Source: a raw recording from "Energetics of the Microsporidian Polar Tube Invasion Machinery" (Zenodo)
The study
The authors examine the energetics of the polar tube, the invasion apparatus of microsporidia. In this part, live Anncaliia algerae spores are filmed in a polar tube firing (germination) assay in media thickened with 0, 0.5, 1, 2, 3 or 4% methylcellulose, which raises the viscosity of the medium.

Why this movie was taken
It is one recording of many, collected so that spores could be compared across viscosities. This is Spore 14 of the 0% control, without thickener. There is one greyscale channel of high-speed transmitted light (exact contrast method uncertain) and no fluorescent marker; brightness reflects refraction and focus. Single panel, 71.8 by 25.2 µm, 0.1524 µm per pixel; 211 frames 7.59 ms apart (about 132 per second), 0 to 1.59 s. Time 0 is only the clip start; the germination trigger, its timing and the temperature are unknown. The authors cropped the clip in space and time around one spore, so earlier and later events are missing, and other objects may be in view. Anything out of the focal plane may be blurred or invisible. Light smoothing and a fixed nonlinear contrast curve were applied, boosting faint detail.

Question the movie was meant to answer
In medium without thickener, does this spore fire a polar tube during the clip and, if so, when, along what path, how far and how fast?

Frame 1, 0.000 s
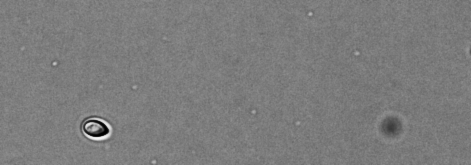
This is a dormant-looking spore of *Anncaliia algerae*, a microsporidian parasite that infects by firing a polar tube. From other work, a chitin-rich wall encloses the infectious sporoplasm, a posterior vacuole and the tube, which is anchored at the anterior pole and coiled inside. On germination, pressure is thought to build, probably by water entry, and the tube bursts through the thin apical wall, everting like a turned-out glove finger. It reaches many spore lengths, often within about a second or two, and the sporoplasm is squeezed through it, ideally into a host cell. Extension must overcome drag from the surrounding medium and friction within the tube and spore. The study tests this by varying external viscosity, and this unthickened control supplies the baseline.

The spore has not visibly fired: no tube leaves either pole, and the wall outlines an intact, plump egg about 4 µm long. Its highly refractile rim and brighter, mottled interior fit a spore still holding its contents, though the coils and vacuole cannot be identified. The tapered end, facing the open length of the field, may be the anterior pole, but only the exit site would settle that. Whether germination has already been triggered internally cannot be told from this frame.

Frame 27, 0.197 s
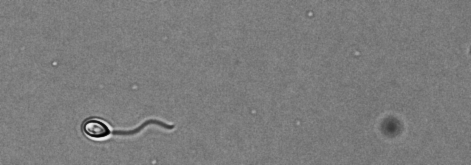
The spore has fired: its polar tube burst from the tapered end between 0.068 and 0.098 s, confirming that end as the anterior pole. The tube began as a stub of about 1 µm and had roughly doubled by 0.129 s. Extension then sped up from about 30 to more than 100 µm/s, reaching roughly 10 µm of path, over twice the spore's length, by 0.197 s. The slow start may reflect resistance at the apical exit or the work of setting the coiled tube moving; these frames cannot separate the two.

The first straight stretch and bend largely keep their place while the tip advances and curves again, as expected if new tube is added at the tip by eversion rather than the whole tube sliding forward. The spore barely recoils and stays plump, but its interior mottling rearranges, probably as coils leave and the vacuole or sporoplasm shifts. No cargo can be distinguished inside the tube, and no sporoplasm has emerged.

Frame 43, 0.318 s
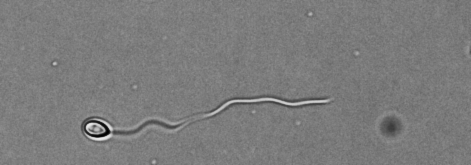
The polar tube is now in its fast phase, everting about 26 µm more in 0.12 s to reach roughly 36 µm of path, about nine spore lengths. Its apparent speed holds near 150-190 µm/s until about 0.28 s, then climbs to about 250 and, in the last 23 ms, to roughly 370 µm/s. Falling friction as less tube remains coiled inside could explain this, as could rising pressure. However, the tube crosses the focal plane along its middle stretch, shown by its contrast reversing, so tilt may hide some earlier length and exaggerate the acceleration.

Each new bend stays where it formed while the tip runs on, strengthening the case for eversion at the tip. In that mode the laid-down tube barely moves, so outside drag should act mainly near the tip. The spore stays anchored in place and plump, suggesting its rigid wall holds shape as contents are redistributed. No sporoplasm has emerged.

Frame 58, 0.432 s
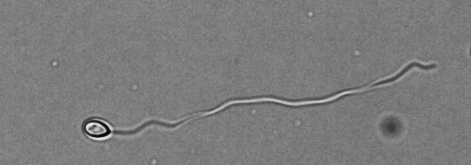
The polar tube is slowing. It adds about 17-18 µm to reach roughly 54 µm of path, about 13 spore lengths, while tip speed falls from about 300 µm/s at first to about 160 µm/s near 0.37 s, then to roughly 50-90 µm/s. Depleted coils, falling spore pressure or rising friction could brake it. However, the distal tube blurs and then reverses contrast as it crosses the focal plane, so motion in depth may make the slowdown look steeper.

The earlier picture of laid-down tube barely moving needs qualifying: the proximal bends stay put, but after 0.379 s the last several micrometres shift sideways by about 1-2 µm and buckle into a sharp bend. This may be relaxation of a flexible, newly everted end, or tube still being pushed forward behind a slowing tip. The spore remains plump and stationary, and no sporoplasm is visible at the tip.

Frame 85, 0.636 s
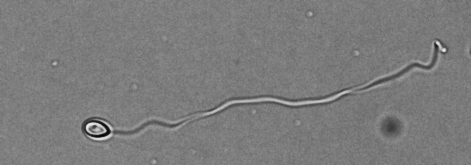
The polar tube is reaching the end of its extension. It adds only about 5 µm, for a visible path near 59 µm, or 14-15 spore lengths. Most of that is laid down by 0.530 s at roughly 35-60 µm/s; afterward the traceable length hardly grows. Exhausted coils or spent driving pressure could both stop it.

The distal few micrometres now change shape rather than advance: the tube steepens sharply between 0.530 and 0.568 s, then its end hooks and folds back while the proximal tube stays put. This favours a flexible end reorienting or buckling under residual push, perhaps also from contents moving inside. The hooked end has reversed contrast, so it probably lies at a different depth and may hide further elongation.

By 0.636 s the hook appears as a short segment ending in a bright dot under 1 µm wide. This could be tube seen end-on or the first emerging sporoplasm; a growing droplet would distinguish them. The spore remains plump, so emptying is not evident from its outline.

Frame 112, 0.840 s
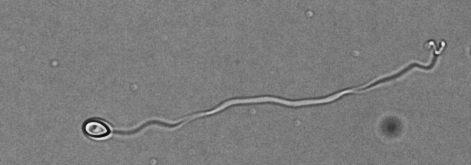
The polar tube is still lengthening slowly, folding near its tip instead of reaching further. The hooked end swings back against the stem, turns outward again by 0.704 s, and opens into a zigzag by 0.840 s, when a faint new curl appears beyond the last bright spot. This adds roughly 2.5-3 µm, most visibly between 0.666 and 0.704 s, bringing the visible path to about 62 µm. Weak residual eversion with the tip changing direction could produce the folds, as could compressive buckling; overlap and depth limit the measurement.

My earlier suggestion that extension was ending was therefore early, and the bright dot has not grown into a droplet, so it was more likely the tip or a fold seen partly end-on.

The tube's middle stretch looks broader and less brightly refractile from about 0.77 s. Fixed particles across the field soften at the same time, so the focus is drifting and this change is no evidence that cargo is distending the tube. The spore stays plump, and no emerged sporoplasm is identifiable.

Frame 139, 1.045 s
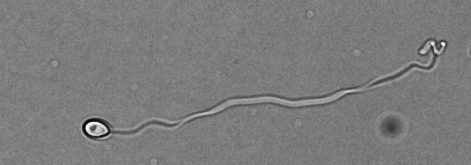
The polar tube is still creeping forward at its far end. The faint curl beyond the zigzag becomes a distinct arm about 2 µm long, pointing back toward the spore, while the older folds largely hold their place. This adds perhaps 1.5-2 µm, bringing the visible path to about 64 µm, at roughly 10 µm/s or less, far below the peak of about 370 µm/s. New length beyond fixed folds favours weak residual eversion over buckling alone, although part of the arm may simply have come into focus.

The arm ends bluntly and looks slightly broader than the folds. That could be swollen tube, early sporoplasm at the opening or defocus, but no rounded droplet has formed.

The middle stretch now shows a paler core with a fine central line, and the spore's rim and mottling change too. Neither can be read as moving contents here, because fixed particles across the whole field lose more than half their brightness over the same interval, showing a shared shift of focus. The spore remains plump.

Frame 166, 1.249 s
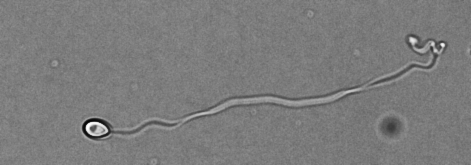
The polar tube creeps for most of this interval, then lurches forward. Up to 1.211 s its terminal arm gains only about 1 µm, roughly 5-7 µm/s, while its end bends outward. In the next 38 ms the end turns sharply away from the stem and adds about 1.5-2 µm, at least 40 µm/s, bringing the visible path to about 67 µm. The older folds stay put, again favouring growth at the tip. Such stop-and-go motion could mean pressure or cargo overcoming a local obstruction, although an end swinging into focus would look similar.

The new end carries a bright, angular head about 1 µm across, joined by a narrower neck. This is the best candidate yet for sporoplasm starting to emerge, but it could be tube seen partly end-on; continued rounding and growth would decide.

The spore stays plump as its internal dark patch changes shape, and the tube's middle loses its fine central line. Both fit moving contents, but neither identifies cargo.

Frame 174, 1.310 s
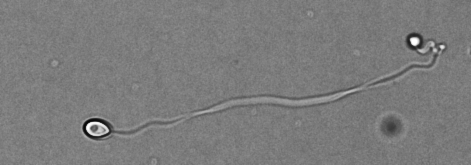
The spore now appears to be delivering its sporoplasm, about 1.2 s after the tube burst out. The angular head at the tube's end rounds up by 1.257-1.272 s, then swells as a smooth, strongly refractile droplet. Its outer edge grows from roughly 2.4 to 2.7 µm across by 1.310 s, although its dark optical rim inflates these sizes. Growth at the end of the tube favours cargo exiting over tube seen end-on. Rounding suggests membrane-bound contents relaxing after squeezing through the narrow tube, though a nucleus cannot be resolved. The lurch before 1.249 s may have been partly cargo emerging rather than new tube.

As the droplet emerges, the polar tube stops lengthening and begins to tighten. The wavy bends near the spore flatten, the far fold is drawn back by about 0.5 µm, and the spore is tugged about 0.07 µm toward the tube. *A. algerae* tubes are known to shorten rapidly once sporoplasm is released (PMC10468886), and this looks like the start of that recoil. The tube beside the spore also loses about a sixth of its contrast while particles keep their focus, as expected if it is emptying.

The spore's wall keeps its shape while its dark internal patch becomes rounder and slightly larger. An expanding posterior vacuole could be pushing out the remaining contents, but this is a guess. No host cell is visible at the exit.

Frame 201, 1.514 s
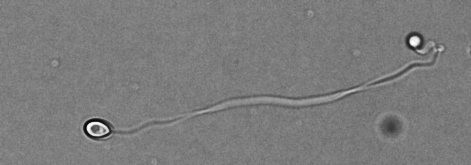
Sporoplasm delivery is slowing but has not clearly stopped. The droplet at the tube's end stays round and attached, and its outer rim widens from about 2.7 to 2.8 µm by 1.41 s, then creeps to about 2.9 µm by 1.514 s. Most cargo is probably already out or the driving pressure has fallen; a partial blockage would look similar, and the late widening could also be the droplet taking up water. Its stable, sharp edge suggests an intact membrane-bound sporoplasm rather than leaking fluid, though no nucleus is resolved.

The polar tube adds no length and keeps tightening. The bends near the spore flatten further, the far fold is drawn back about another 0.4 µm, and the spore has now been pulled about 0.15 µm toward the tube. The tube beside the spore has lost about a third of its contrast from before release. This fits emptying: in another microsporidian, *Vairimorpha necatrix*, electron-lucent tubes are narrower than cargo-filled ones (PMC10931468).

Inside the spore, the dark patch enlarges by about a third while the wall stays plump. Particles hold steady focus, so this probably reflects a real change inside, such as a watery vacuole replacing refractile contents. In *Nosema bombycis* the vacuole expands against the spore content and remains in the empty coat (PMC10865828).

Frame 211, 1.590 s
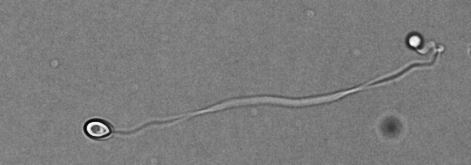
The system has almost come to rest: the sporoplasm droplet stays round and attached at about 2.9 µm across its outer rim, widening by no more than about 0.05 µm, and neither the polar tube's path nor its folds change beyond frame-to-frame flicker. Cargo outflow has ended or become very slow, and the droplet shows no sign of bursting or detaching. In other work such droplets can stay on the tube for minutes (PMC10468886). The spore keeps its plump outline while its internal dark patch enlarges only slightly, so its rigid wall apparently holds shape after discharge, although how much content remains inside is unclear.

The tightening seen since the droplet emerged has also stopped, leaving the tube straighter near the spore and fainter than before release. That is consistent with a largely emptied, relaxed tube. The apparent breadth of its middle is mostly defocus, since it narrows to a bright line where it crosses the focal plane.

Overall, this unthickened control fired at about 0.07-0.10 s, laid down most of its roughly 65-67 µm visible path by 0.43 s at up to about 370 µm/s, then released apparent sporoplasm from about 1.25 s as the tube tightened. Motion in depth makes these lengths and speeds approximate.

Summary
A microsporidian spore infects by everting a coiled, anchored tube, probably under internal pressure, and passing its sporoplasm through it. This *A. algerae* spore fired from its tapered anterior end at 0.068-0.098 s. After a slow start, the polar tube reached about 36 µm of path by 0.318 s, peaking near 370 µm/s, and about 54 µm by 0.432 s. Proximal bends stayed where they formed while the tip advanced, which supports eversion at the tip. The tube then slowed; its flexible end hooked and folded as it crept to about 65-67 µm by 1.249 s. From about 1.25 s a refractile droplet, probably sporoplasm, rounded up at the tip, swelled quickly to 2.8 µm across its outer rim by 1.41 s, crept to just over 2.9 µm, and stayed attached to 1.590 s. As it emerged, the tube tightened: bends near the spore flattened, the far fold was drawn back by almost 1 µm, and the spore was tugged about 0.15 µm toward the tube, which also lost contrast. The spore wall kept its plump shape while a dark patch inside enlarged, perhaps because an expanding vacuole replaced the cargo. Focus drifted up to about 1.1 s, so the earlier broadening of the tube's middle says little about its contents. Pressure, coils, vacuole and nucleus were not resolved.

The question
Yes, the spore fires in medium without thickener: it is intact at 0.000 s, and the tube bursts out between 0.068 and 0.098 s. The tube takes a gently wavy path away from the anterior pole, then turns sharply and folds back near its end. Its visible path is about 65-67 µm, roughly 16 spore lengths, but its greatest net reach is only about 55 µm, near 0.53 s, before the end folds back. Most length is laid down by 0.432 s, peaking near 370 µm/s just before 0.318 s, then falling below 100 µm/s. The movie answers whether and when clearly, but path, distance and speed partly: contrast reversals show motion in depth. One spore cannot show any effect of viscosity.

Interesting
1. The droplet appears about 0.8 s after fast extension ends. Cargo transit may outlast eversion, or its exit may be delayed by the folds. A pause before release is also described in other microsporidia (PMC10931468). The delay is fairly certain, its cause is not. Labelling nuclei and membranes and filming at high speed would show when cargo enters and leaves the tube.

2. The tube's end folds while still creeping, then lurches forward before the droplet rounds up. A J-shaped hook is known at the end of *A. algerae* tubes (PMC10468886), but weak residual pressure, buckling or cargo clearing an obstruction could explain the extra folds and the lurch. Confidence is moderate for the folding and low for the mechanism, because depth is hidden. Three-dimensional imaging of a labelled tube wall, across viscosities, would separate elongation from bending.

3. The tube tightens and tugs on the spore just as the droplet emerges, while a dark patch inside the spore enlarges. Loss of internal pressure or cargo may let a stretched tube recoil, and vacuole expansion may replace the cargo. Confidence is high for the tightening, since particles stay fixed and in steady focus, and moderate to low for the causes. A tube-wall label, a vacuole dye and longer filming could test recoil, replacement and detachment.

